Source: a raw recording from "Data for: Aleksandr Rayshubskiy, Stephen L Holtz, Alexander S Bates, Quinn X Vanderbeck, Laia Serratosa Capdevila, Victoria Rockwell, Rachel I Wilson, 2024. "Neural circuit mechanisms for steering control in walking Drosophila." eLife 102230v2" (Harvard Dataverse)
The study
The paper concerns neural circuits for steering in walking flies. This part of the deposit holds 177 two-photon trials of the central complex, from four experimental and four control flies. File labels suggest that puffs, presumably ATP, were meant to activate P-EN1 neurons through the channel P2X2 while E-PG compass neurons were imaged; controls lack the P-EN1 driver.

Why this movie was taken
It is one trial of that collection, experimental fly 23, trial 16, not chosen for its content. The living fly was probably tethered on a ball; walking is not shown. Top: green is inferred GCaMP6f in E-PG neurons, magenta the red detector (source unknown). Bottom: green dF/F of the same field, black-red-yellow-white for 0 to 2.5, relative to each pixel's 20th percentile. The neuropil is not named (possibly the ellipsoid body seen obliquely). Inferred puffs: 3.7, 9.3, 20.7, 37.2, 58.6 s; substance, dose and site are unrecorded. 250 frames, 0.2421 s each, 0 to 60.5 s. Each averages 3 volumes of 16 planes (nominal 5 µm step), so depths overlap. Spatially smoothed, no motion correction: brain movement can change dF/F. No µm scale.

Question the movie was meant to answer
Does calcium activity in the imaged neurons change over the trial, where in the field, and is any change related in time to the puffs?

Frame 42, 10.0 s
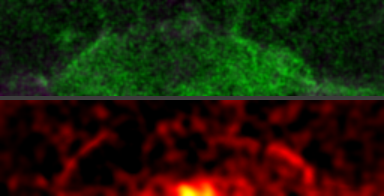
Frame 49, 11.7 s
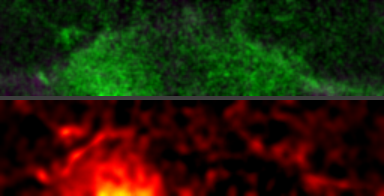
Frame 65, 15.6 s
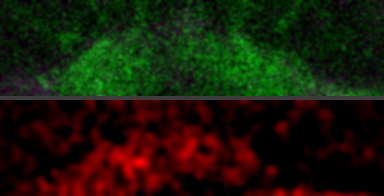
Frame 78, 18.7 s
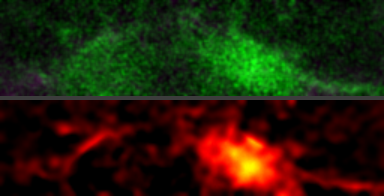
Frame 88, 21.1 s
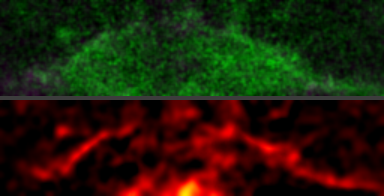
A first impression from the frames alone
A thin rim of E-PG neuropil lights with the puff-recruited midline group while the flank it bounds falls silent. Seen: a sharp curved rim is bright at 10.0-10.2, 22.4, 37.9-38.1 and 60.5 s, when a midline patch or band is active and the flank interior is mostly near baseline. In the raw signal at 22.4, 38.1 and 60.5 s the margin looks like a rounded lobe, and at 60.5 s like a crescent set off from the flank by a darker gap. The notes place its onset one frame after the patch at the fifth puff and find little whole-brain shift then. After the weakest midline response (first puff) no clear rim is seen. Inference: the recruited neurons may have a second arbor or axon bundle here, another labelled cell type may be driven, or the puff may cause a slow local bulge. The rounded contour keeps the bulge a serious alternative; persistence for 1-2 s fits a brief pressure pulse less well.

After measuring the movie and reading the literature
Rim is probably the active compass cells' fibre
The thin rim beside the fly's ring-shaped compass is a labelled strand, visible even at rest, that brightened with activity at the bottom of the ring in all five usable movies, including one from a control fly, so it is probably a fibre of those compass cells, although the strand was not traced to them.

What is missing comes first. The strand was not traced to the midline patch, because 16 planes are averaged into each frame; no structural marker exists; and one control fly was tested. Cause and destination are inferred.

E-PG neurons are the fly's compass cells. Their dendrites fill the ellipsoid body, where one active sector, the bump, marks heading; they also send processes to the bridge and gall. A puff meant to excite P-EN1 cells moves the bump from the right flank to the bottom midline, and a thin rim on the right margin lights too.

The rim is real. It follows 5 of 5 puffs, weakly after the first, when the midline response is also weakest. It is faintly visible at rest and brightens in place: the peak goes from about 0.23 to 0.50-0.56, while its outer edge stays at 5.5-6.5 pixels in rim-on and quiet averages. Correlation with the midline is 0.84 and does not fall when image shift is regressed out.

The pairing repeats. In 5 of 5 usable movies from 4 flies, a strand outside the ring follows the midline patch. The strand pixel was chosen on one half of each movie and tested on the other after removing local background; all 10 halves beat a shifted null, with r from 0.40 to 0.81. Of 34 midline events, 31 had a strand response above quiet times, by a lenient threshold. Of the 10 events more than 2.5 s after a puff or before any, 7 did, five of them among six in the control fly that lacks the P-EN1 driver.

Several measurements go the other way. In the control the midline itself rises after puffs (p = 0.04), so it is not free of puffs, and its strand correlation fell from 0.81 to 0.40 and 0.57 without background. The main movie has no midline event away from puffs. Points beside the strands correlate too, up to 0.69, as does dark tissue beside the rim, 0.53, so averaging and diffuse light inflate the figures; a thin line nevertheless survives background removal. In three movies the two halves chose different places along the strand or tract. The rim lags the patch by 0.1-0.4 s, which leaves room for a neighbouring wedge beyond the field edge.

The best explanation is a labelled process of the E-PG cells forming the patch, possibly bound for the gall. The nearest known result is the connectome finding that each E-PG reaches dorsal or ventral gall according to wedge. What is left as new is seeing, in living flies, a margin strand that follows a distant sector and not the flank beside it. The source paper reports the jump but, in the passages read, only ring sectors. This is ordinary anatomy made visible, and a warning for drawing regions at the ring's edge.

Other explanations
1) Tissue bulge or movement: about 5%. For: margins flash with motion at other times, shifts reach several px, and fly19_10 strands correlate with shift (0.61). Against: in-place brightening, motion-partial r of 0.34-0.78 in all 10 held-out halves.
2) Diffuse light or out-of-focus overlap from the averaged planes: about 8%. For: off-strand points near the strand also correlate (up to 0.66 in fly17, 0.63 control, 0.69 fly19_29, 0.66 fly19_10), some of them lying in neuropil or along the strand; dark tissue beside the rim r = 0.53. Against: a thin line survives local background subtraction. Overlap of a separate deep strand with the flank is expected and does not remove it.
3) A neighbouring wedge just outside the field: about 20%. For: rim lags the midline by 0.1-0.4 s, best at one frame, and the patch is cut by the edge. Against: in the other movies the best lag is 0 or 1 frame.
4) Another labelled cell type recruited by ATP: about 5%. Against: control without P-EN1 driver, and GCaMP driven by 60D05-LexA.
5) Local arbor of the same cells rather than a fibre: about 10%. In fly17 the strand looks continuous with the lateral tract.
Rivals 3 and 5 overlap with the main account.

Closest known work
Nearest: PMC9477501 (Hulse et al. 2021; opened in passages). All E-PGs arborise in the gall, in the dorsal or ventral compartment according to wedge. Same: predicts wedge-specific processes outside the ring. Differs: connectome without calcium signals.
PMC5440168 (Turner-Evans et al. 2017; opened in passages): E-PGs imaged in the gall while P-ENs are activated, in a dissected brain. Differs: no strand compared with a moving bump.
PMC6283239 (Wolff and Rubin 2018; opened in passages): E-PG naming and gall projection, anatomy only.
PMC12279373 (source; opened in passages): bump in the ring only.
PMC6150698 and PMC5306390: abstracts seen only.
Left as new: only the in-vivo sight of a ring-margin strand following one ring sector and not the flank beside it.

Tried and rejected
Bulge: contour tracked apart from brightness, registration, shift regression; not supported.
'No rim after the first puff': wrong, weak rim of +0.43.
Left margin as mirror partner: no relation to midline (r = -0.05).
Strand points in the other movies were first picked by eye from the same data, which is circular; repeated with half-movie selection, local background removal and a shifted null. The correlations fell in the control but stayed above the null.
Earlier claim that the pairing needs 'neither P-EN1 activation nor pressure' is narrowed: one control fly, and its midline tends to rise after puffs (p = 0.04).
First registration script failed and was replaced. fly19_11 discarded. PMC8356802 and PMC4704792 could not be opened. No search was left to look further for fibre imaging.

